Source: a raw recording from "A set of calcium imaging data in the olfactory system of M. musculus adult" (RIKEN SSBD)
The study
Two-photon GCaMP imaging in living adult mice of olfactory sensory neurons and of mitral/tufted cell dendrites in olfactory bulb glomeruli, under controlled nasal airflow and odor presentation. Series vary airflow rate, odor, odor dilution, and periodic versus continuous airflow.

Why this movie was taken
It is one trial of many, not chosen for what it shows, and may be uneventful. It images the olfactory bulb, inferred to be mitral/tufted cell dendrites in glomeruli; the GCaMP variant is not recorded. Odor: acetophenone 1:100, with continuous nasal airflow instead of sniff pulses (all inferred from file labels; the odor itself may be pulsed). Stimulus times are not recorded; onset at about 54 s is inferred from other sampled trials of the series. Both panels show the same 509 x 24 µm strip. Top, gray: fluorescence. Bottom: dF/F against the 47-52 s mean: black no change, red +30%, yellow +80%, white +150% or more, blue -25%, cyan -50%. The fixed scale can clip. 207 frames, 0.106 s apart, each the mean of 3 scans, cover 47.0-68.8 s of a 77 s recording. Blurred for display; no motion or bleaching correction, and detector offset not subtracted.

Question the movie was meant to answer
Does fluorescence in this strip change around odor presentation under continuous airflow, and if so where, when and in which direction?

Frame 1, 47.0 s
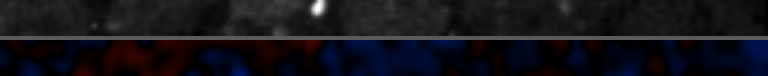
Glomeruli of the olfactory bulb are where smell first reaches the brain: axons of olfactory sensory neurons sharing one receptor type converge there and release glutamate onto the apical dendritic tufts of mitral and tufted cells. The GCaMP signal here comes, by inference, from those tufts, where it reports calcium entering through synaptic receptors and voltage-gated channels. Periglomerular and short-axon cells shape this input and can also suppress it, so an odor may raise calcium in some glomeruli and lower it in others. In other work, sensory neurons also respond to airflow pressure, and sniffing breaks input into rhythmic bursts. Holding airflow continuous removes that imposed rhythm, so the trial asks how the dendrites respond to acetophenone without it.

The dendrites are now at rest, about 7 s before the inferred odor onset. Broad, dim patches of neuropil separated by darker gaps are probably neighbouring glomeruli cut by this narrow strip. One compact, very bright body is perhaps a juxtaglomerular cell soma or a strongly labelled process; its brightness alone does not mean it is active. Calcium departs only weakly from baseline, with small rises and dips mixed along the strip, which spontaneous activity or detector noise could equally explain. No glomerulus stands out as activated.

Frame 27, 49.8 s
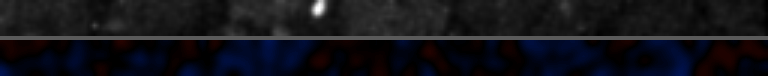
The mitral/tufted dendrites are still at rest before the inferred odor, but their resting calcium may not be perfectly flat. In the glomerular patch beside the very bright body, GCaMP dips at about 47.4 s, rises weakly across much of the patch around 48.0-48.4 s, then fades and is slightly low again now. A patch farther along rises faintly around 48.4-48.8 s, partly out of step with the first. All of these swings stay well below +30%, so none counts as a clear event.

Their spread across whole patches hints at shared spontaneous activity: in other work, external tufted cells burst spontaneously, and gap junctions and glutamate spillover synchronise dendrites within a glomerulus. Noise or slight tissue motion remains possible, although motion of the whole field would not easily explain the differing timing. The bright body stays nearly constant, so it gives no sign of activity. Any odor response must exceed this background.

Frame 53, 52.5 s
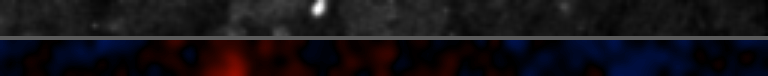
The mitral/tufted dendrites are still in their pre-odor state, and the patch beside the very bright body remains the most restless. Its GCaMP signal rises nearly 10% across most of its width at 50.1 s, is back near baseline by 50.7 s, then makes its strongest swing so far: up about 14% on average at 51.3 s, with a hot spot near 25%, and down to about -13% by 51.9 s. Most other glomeruli vary by only a few percent and do not follow it. This fits the earlier suggestion that the glomerulus has its own spontaneous activity, probably bursts of tufted cells synchronised within it. The bright body holds its position, so tissue movement is a weak explanation.

By 52.5 s the patch itself is back near baseline while its far edge is about 10% up. A few dendritic branches or a juxtaglomerular cell there may be active, or this may be one more of the patch's own small swings. It precedes the inferred odor by about 1.5 s, so it is probably not an odor response.

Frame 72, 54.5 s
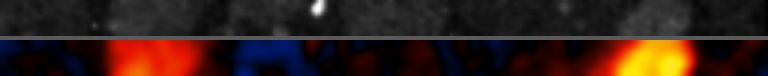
Acetophenone has very probably reached the bulb: two separate glomeruli switch on together. Both are near baseline at 54.2 s, apart from a faint, flicker-sized rise in the one on the near side of the restless patch. By 54.5 s that glomerulus is roughly 35% up, and the other, well beyond the bright body, is about 70% up and newly visible in raw fluorescence. Whole tufts light up with sharp borders while the bright body holds still, which argues against motion. Sensory neurons with acetophenone-sensitive receptors probably release glutamate there, depolarising the dendrites and opening calcium channels. The unequal rises may reflect receptor sensitivity or differing onset.

The restless patch between them dips by only 6-8% at 54.2 and 54.5 s. Inhibition by periglomerular or short-axon cells is possible, but the patch has dipped further than this before the odor. The edge rise at 52.5 s became a rise of about 13% across the patch at 52.6 s and was gone by 52.8 s, so it was probably another brief spontaneous swing.

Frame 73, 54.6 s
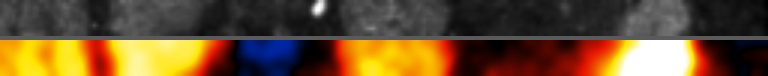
Acetophenone is now recruiting the bulb in a staggered wave: within about 0.1 s, mitral/tufted tufts in two more glomeruli switch on. The one just beyond the bright body and the one at the strip's near end were both close to baseline at 54.5 s and are now roughly 65-75% up. The two early responders keep climbing, the nearer to about 100% and the far one past the +150% ceiling. With no sniff pulse imposed, the stagger probably reflects odor concentration building in the nose: sensory neurons with more sensitive receptors fire first. Differences in airway position or local inhibition could also delay a glomerulus.

The restless patch dips to about -12% while glomeruli on both sides light up. Stray light from them would raise its signal, so the dip is probably real, but it is no deeper than the patch's spontaneous dip at 51.9 s. Lateral inhibition is therefore possible rather than shown; reduced spontaneous firing or lost excitatory drive would look the same.

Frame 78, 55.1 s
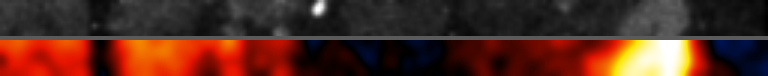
The first response to acetophenone is a brief burst that peaks at different times in different glomeruli. The nearer early responder is already falling by 54.7 s, while the near-end glomerulus passes +150% and the one beyond the bright body tops out near +100%. The zone between that one and the far glomerulus peaks more weakly at 54.8 s. By 55.1 s the near-end glomerulus is down to about 35%, the one beyond the bright body is at or just below baseline, and only the far glomerulus stays near the ceiling.

The restless patch escapes its dip, reaching about 80% at 54.9 s before fading. Lateral inhibition, if it caused that dip, therefore delayed this glomerulus rather than silencing it; weaker or later sensory input could add to the delay.

Falling calcium despite continuous airflow suggests feedback inhibition from periglomerular cells onto sensory terminals and tufts, receptor adaptation, or the end of a tufted-cell burst. A brief odor pulse remains possible, but the far glomerulus's persistence suggests decay is partly set locally.

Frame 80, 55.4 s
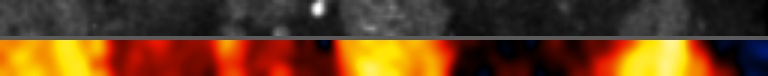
Two glomeruli fire a second calcium burst together, so acetophenone's first burst was not the end of the response. The one just beyond the bright body sinks slightly below baseline at 55.3 s, then jumps to about 70% by 55.4 s, with fine bright strands, probably dendritic branches, in raw fluorescence. The near-end glomerulus climbs from about 25% to 70% in the same step.

These two also switched on together about 0.8 s earlier, which suggests shared timing: tufted cells bursting rhythmically as periglomerular inhibition wears off, or common drive from residual breathing or pulsed odor. One repeat cannot establish a rhythm, but it makes lasting receptor adaptation an unlikely cause of their earlier decay.

The early responders do not join: the nearer one drops to about 20%, and the far one declines gradually to roughly 95%, consistent with more sustained input. The restless patch stays weak except for one narrow band.

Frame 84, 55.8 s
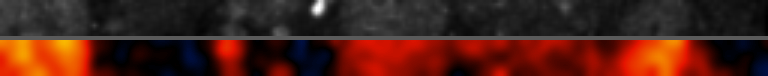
The second burst spreads to the bulb's other burst-following regions, then collapses. The near-end glomerulus and the one just beyond the bright body reach about the +150% ceiling at 55.5 s. The restless patch, which fired last in the first burst, now climbs almost in step with them, already about 55% up at 55.5 s; the zone before the far glomerulus trails, peaking near 50% at 55.6 s. By 55.8 s the near-end glomerulus is at about 50%, the one beyond the bright body about 20%, and the restless patch at baseline.

The two leaders took about 0.75 s between bursts, the restless patch only 0.6 s, so the leaders' first volley probably came early, as odor arrived, before all regions fell into common timing. A shared pacing input, such as residual breathing or pulsed odor, fits this better than independent tufted-cell rhythms.

The nearer early responder instead sinks to baseline, perhaps through adaptation or inhibition from active neighbours. The far glomerulus declines steadily from about 80% at 55.6 s to 45%, while tissue beyond it stays close to baseline apart from a small, brief local dip.

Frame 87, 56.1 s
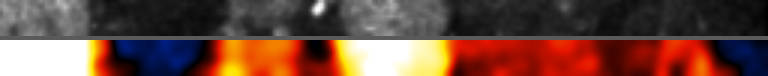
The third burst begins about 0.55 s after the second in the leading glomeruli and is a little stronger there. The near-end glomerulus and the one just beyond the bright body switch on together at 55.9 s, and by 56.0 s most of both tufts is at the +150% ceiling, with brighter raw fluorescence than before. The followers are no stronger: the restless patch, slightly low at 55.9 s, jumps to nearly 50% at 56.1 s, and the zone before the far glomerulus reaches only about 25%.

The restless patch has now peaked at 54.9, 55.5 and 56.1 s, an even spacing of about 0.6 s. A regular shared pacer is therefore plausible, with the leaders' unequal intervals explained by their early first volley; breathing, pulsed odor or coupled network bursting could each supply it. The patch's shallow dip before it fires could be brief lateral inhibition, or simply the trough between bursts.

The early responders have left this rhythm: the nearer one slips to just below baseline, about -7%, while its neighbours fire, and the far one fades to roughly 20%. Receptor adaptation that only ended the odor response would not push the nearer one below rest; inhibition or loss of resting input might.

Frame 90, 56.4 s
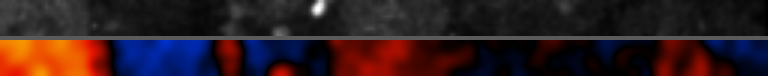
The third burst ends across the whole strip, and the mitral/tufted dendrites probably stop taking in calcium almost together. The glomerulus just beyond the bright body falls from about 135% to 87%, 39% and then 13%, at least halving every 0.1 s after the first step. Even GCaMP6f switches off with a half-time of about 60 ms at body temperature [PMC5138832], so this points to an abrupt stop in firing and to a fast indicator. The near-end glomerulus falls later, still holding about 50%, which suggests longer firing or larger calcium influx.

The restless patch drops from nearly 50% to slightly below baseline, apart from its near edge and a compact spot, perhaps a dendrite or juxtaglomerular soma. Feedback inhibition or a pause in shared input could cause the common shutdown.

The nearer early responder sinks further, to about -13%, as its neighbours quieten. Inhibition there may outlast their burst, or its resting firing has stopped; fading stray light may also help unmask the dip. The far glomerulus is nearly back at baseline, with only narrow streaks along its outer side still about 15% up.

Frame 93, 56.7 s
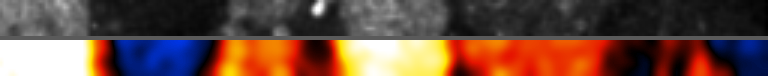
Acetophenone drives a fourth burst about 0.6 s after the third, again led by the same two glomeruli. By 56.5 s the near-end tuft is already about 100% up and the one beyond the bright body about 60%; both reach the ceiling at 56.6 s, and the latter begins to fade along one side by 56.7 s. The restless patch, still mostly low at 56.5 s, follows with the zone before the far glomerulus, reaching roughly 50% and 40% by 56.7 s. The patch's spacing is again 0.6 s, so a regular pacemaker near 1.7 Hz looks likely: residual breathing, pulsed odor or coupled tufted-cell bursting.

The nearer early responder stays about 15% low beside a saturated neighbour, so fading stray light did not create its dip. Because the dip hardly follows the bursts, its suppression is probably sustained, through lasting inhibition or lost resting input.

The far glomerulus has also left the rhythm and sits close to baseline. A thin strip just past its outer border does fire with the burst, by about 35%; it probably belongs to a neighbouring tuft or process with its own drive.

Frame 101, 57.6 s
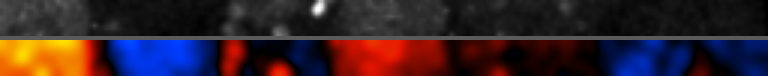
Acetophenone drives a fifth burst 0.6 s after the fourth, and it too is brief. The near-end glomerulus and the one beyond the bright body relight together at 57.2 s and reach the ceiling at 57.3 s, when the restless patch (about 45-50%) and the zone before the far glomerulus (about 30%) join. By 57.6 s the leaders are down to about 60% and 25%. Since the second burst the interval has stayed close to 0.6 s in every burst-following region, so the pacing is regular. Regular breathing, fixed odor pulses or a stable network rhythm all remain possible.

Between bursts the near-end tuft now falls only to about 60%, higher than its earlier troughs of 25-50%, so calcium is probably accumulating or input persists.

The restless patch is about 13% low at 57.1 s but recovers to baseline as the leaders fire. Its low phase therefore looks more like after-inhibition or lost drive than neighbour-triggered inhibition, although stray light could mask a dip.

The nearer early responder stays suppressed at about -20%. The far glomerulus has now slipped below its resting level too, to about -10%, so both first responders have gone from excitation to suppression. The thin strip beyond it keeps firing with the bursts.

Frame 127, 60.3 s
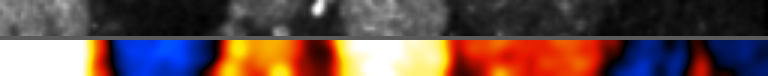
Acetophenone drives five more bursts, bringing the total to ten, about 6 s after onset. The near-end glomerulus and the one beyond the bright body fire together near 57.9, 58.5, 59.1, 59.7 and 60.3 s, each time to about the same height, and fall to about 55-60% and 10-30% in between. The restless patch and the zone before the far glomerulus follow each time, to roughly 50-60% and 25-35%. The 0.6 s interval varies by less than a movie frame. Output is thus paced like sniffing at about 1.65 Hz although airflow is labelled continuous; residual breathing or a regular pulse in the odor supply are the simplest causes, with network bursting less likely to be so exact.

The leaders' low levels no longer climb, favouring persistent input over continued calcium accumulation. Within the restless patch, the compact spot pulses with the bursts but stays 30-40% up between them; a soma or thick dendrite may clear calcium slowly.

The nearer early responder remains about 20-25% low, and the far glomerulus deepens to about -10 to -17%, both almost indifferent to the beat. The thin strip beyond the far glomerulus still fires with each burst, but more weakly, from about 30% to 20%.

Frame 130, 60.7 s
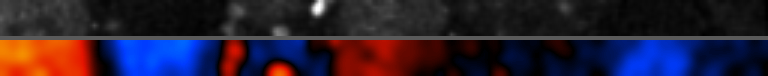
The mitral/tufted dendrites shut off the tenth acetophenone burst together, with every burst-following region falling from the first step. The glomerulus beyond the bright body drops from near the ceiling to about 90%, 45% and then 13%, almost exactly as at 56.4 s. This repeatable decay fits an abrupt stop in firing, with calcium clearance and the indicator's off-rate shaping the fall. The near-end tuft again keeps roughly 45%, probably because its input persists.

The restless patch falls from about 60% to slightly below baseline, so its calcium is pushed under the resting level, through feedback inhibition or a pause in shared drive. The compact spot and near edge remain up, again suggesting slower calcium clearance or continued local firing.

The nearer early responder stays suppressed at about -25%, hardly following the shutdown. The thin strip beyond the far glomerulus goes quiet with the rest, and the far glomerulus itself sinks to about -21%. Inhibition could cause this, but so could lost resting input; part of the step is probably the loss of stray light from the strip and neighbouring zone.

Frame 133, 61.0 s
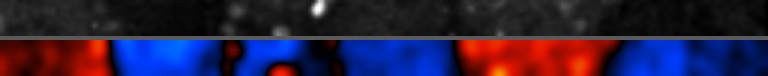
Acetophenone's earlier pattern breaks: the leading glomeruli miss a beat while the zone before the far glomerulus fires without them. That zone is slightly low at 60.8 s, rises faintly at 60.9 s and reaches nearly 30% across its width by 61.0 s, with brighter raw fluorescence and small hotter spots, perhaps dendritic branches or juxtaglomerular cells. The steady bright body argues against motion. The rise comes about 0.65 s after the zone's previous rise, close to the 0.6 s beat, so the pacing input may still be running while only this zone answers it. Its drive is at least partly separate from the leaders'.

The near-end tuft loses the input I took to be persistent, sinking from about 45% to roughly 12%, except for a band at its edge. The glomerulus beyond the bright body undershoots to about -17%, and the restless patch's neuropil dips to about -20%. Odor withdrawal could explain this, with falling concentration sparing one zone or inhibition lifting there, but a shift in network bursting would look alike; offset time is unrecorded. The nearer early responder stays about 25% low and the far glomerulus about 20% low.

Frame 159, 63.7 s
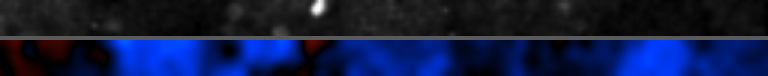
The bulb has stopped bursting and entered a quiet, partly suppressed state, most likely because acetophenone has gone. The zone before the far glomerulus peaks at about 35% at 61.1 s and is back near baseline by 61.4 s, so its solo rise was a single event rather than a new bursting pattern. The near-end tuft also reaches baseline by 61.3 s, and no coordinated burst follows.

The glomerulus beyond the bright body sits at about -25% until 62.6 s, then steps up to about -16% at 62.8 s and -13% by 63.7 s, too slow for indicator decay. Lasting inhibition, afterhyperpolarisation or lost sensory drive could hold its calcium down. The restless patch, about 20-25% low at first, lifts briefly to around -10% at 62.2, 62.8 and 63.2 s and sinks back each time, so weak intermittent input still reaches it.

The nearer early responder and the far glomerulus stay near -25%, so their suppression does not need neighbours to keep firing. Their sharp outlines, with the tissue between and beyond them much closer to baseline, argue against uniform bleaching, and the unchanged bright body argues against a focus shift.

The compact spot fades toward baseline only by about 63.5 s, consistent with slow calcium clearance.

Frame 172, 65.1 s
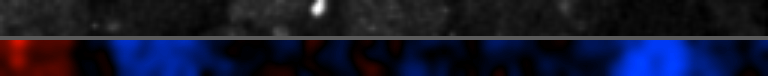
The bulb stays out of its bursting state, but restless-patch and near-end dendrites are regaining weak, rhythmic activity. The restless patch is about 20% low at 63.7 s, then climbs almost to baseline at 64.0, 64.6 and 65.1 s, sinking to about -18% and -10% in between. The near-end glomerulus rises with it each time, by 7-9% overall and about 15% in its strongest strip. The spacing, 0.5-0.6 s, matches the beat of the odor bursts. Residual breathing or another airway rhythm that outlasts the odor would explain this better than odor pulses alone; in other work, sensory neurons and bulb output cells follow the sniff rhythm without odor [PMC7378796]. Each swing is still close to flicker.

The glomerulus beyond the bright body recovers from roughly -13% to near baseline, probably as inhibition lifts or resting input returns. The nearer early responder also eases, from about -23% to -14%, while the far glomerulus stays near -23%. Suppression therefore lifts at different rates in different glomeruli, which favours local causes over bleaching.

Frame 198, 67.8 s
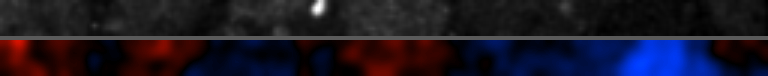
The nearer early responder finally escapes its long suppression, about 6 s after bursting stopped. Its mitral/tufted dendrites are about 12% low at 65.5 s and 6% low by 66.0 s, reach baseline by about 66.4 s, then step up to about 9% at 67.2 s and hold there. GCaMP kinetics are too fast to explain this slow return, so lasting inhibition is probably fading, or resting sensory input is returning. The slight overshoot may be rebound activity. Because the dip reverses, irreversible bleaching or steady drift was not its main cause here.

The glomerulus beyond the bright body also moves about 10% above baseline, while the near-end tuft stays weakly up. The restless patch makes small swings, up 6-8% at 65.7, 66.4 and 66.9 s, still near the earlier 0.6 s beat, then down to about -14% at 67.7 s while both neighbours stay up.

Only the far glomerulus remains strongly low, near -23%. Inhibition or lost sensory drive could hold it there; the steady bright body makes a focus shift less likely.

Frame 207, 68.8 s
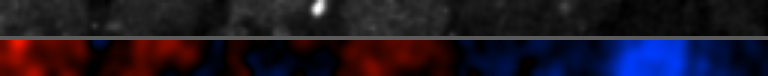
The bulb stays in its post-odor resting state, with no new burst, and its mitral/tufted dendrites show only weak, intermittent calcium changes. At 68.1-68.2 s the near-end tuft, the nearer early responder, the restless patch and the glomerulus beyond the bright body are all up together, by only about 6-15%. By 68.4 s the restless patch is about 7% low while the other three stay weakly up. Common residual drive, such as breathing, could produce the shared rise, but these swings are close to flicker.

The nearer early responder holds about 10% above baseline, so its escape from suppression was not a momentary fluctuation. Slightly raised resting input or lingering rebound excitability could sustain it, though slow drift could too.

The far glomerulus remains near -22%, about 8 s after bursting ended. The low area has almost the same borders as the tuft that lit up first, and the bright body keeps its shape and brightness, so a focus shift or bleaching is unlikely. In other work, suppressed mitral/tufted signals usually go with reduced glutamate input [PMC8059884], which makes lost sensory drive a good candidate beside lasting inhibition. This trial cannot separate them.

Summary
Odor-activated sensory neurons excite mitral/tufted dendrites in each glomerulus, while periglomerular and short-axon cells can restrain them. GCaMP reports the resulting calcium. From 47 to 54.4 s the dendrites showed only weak fluctuations, largest in the restless patch. At 54.5 s two separate glomeruli switched on, and two more followed by 54.6 s. The far one passed the +150% ceiling, stayed high past 55.1 s, and was back near baseline by 56.4 s. The nearer early responder fired briefly. Both then sank below rest, to about -25%. The near-end glomerulus and the one beyond the bright body instead fired ten bursts, 0.6 s apart after a slightly early first volley. The restless patch and the zone before the far glomerulus followed more weakly. Bursting stopped by about 60.7 s, and that zone rose alone, peaking at 61.1 s. Most glomeruli then recovered over several seconds; the far one did not. Inhibition, lost excitatory drive and adaptation could all cause the suppression; the movie does not identify one.

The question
Yes: calcium changes strongly around the inferred odor onset, in both directions and differently in each glomerulus. Increases begin at 54.5-54.6 s, and at 55.1 s the far glomerulus is near the ceiling while others are already falling. Ten bursts run to about 60.7 s. At 56.4 s the nearer early responder is low while the near-end glomerulus stays high; at 61.0 s most of the strip is low while one zone is active. At 68.8 s only the far glomerulus remains strongly low. Where, when and in which direction are clear, but the link to acetophenone is only partly answered: stimulus times are inferred, and one trial has no blank control. Clipping hides the largest peaks, and the unsubtracted offset makes every percentage, up or down, an underestimate.

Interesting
1. The bursts keep a regular beat of about 1.65 Hz despite continuous airflow, varying by less than a frame after the second burst. The restless patch's weak swings from 62 to 67 s fall close to the same beat, so the pacer probably outlasts the odor; before the odor no such locking is clear. Breathing or an airway rhythm fits best, since sensory neurons follow airflow without odor, although 2-4 Hz is usual under anesthesia [PMC7378796]. Regular pulses in the air supply remain possible. I am confident of the beat, moderately of its persistence, and not of its source. Recording respiration, airflow and odor concentration would settle it.

2. The two first responders are also the two that are suppressed during the odor: the nearer from about 56 s to 66.4 s, the far one from about 57 s to the end. The far low area has the tuft's own borders and the bright body is unchanged, so a focus shift is unlikely. In other work, suppressed mitral/tufted signals nearly always came with reduced glutamate input [PMC8059884], so lost sensory drive, perhaps by adaptation, is at least as likely as lateral inhibition. The sequence is clear; the mechanism is uncertain. Imaging glutamate or sensory terminals together with tufts would test it.

3. The zone before the far glomerulus followed the leaders for ten bursts, then rose without them at about the time the next beat was due. It may have answered one more beat as odor fell, or rebounded from inhibition. Timing is clear, cause is a guess; repeated trials with known odor offset and varied duration would help.

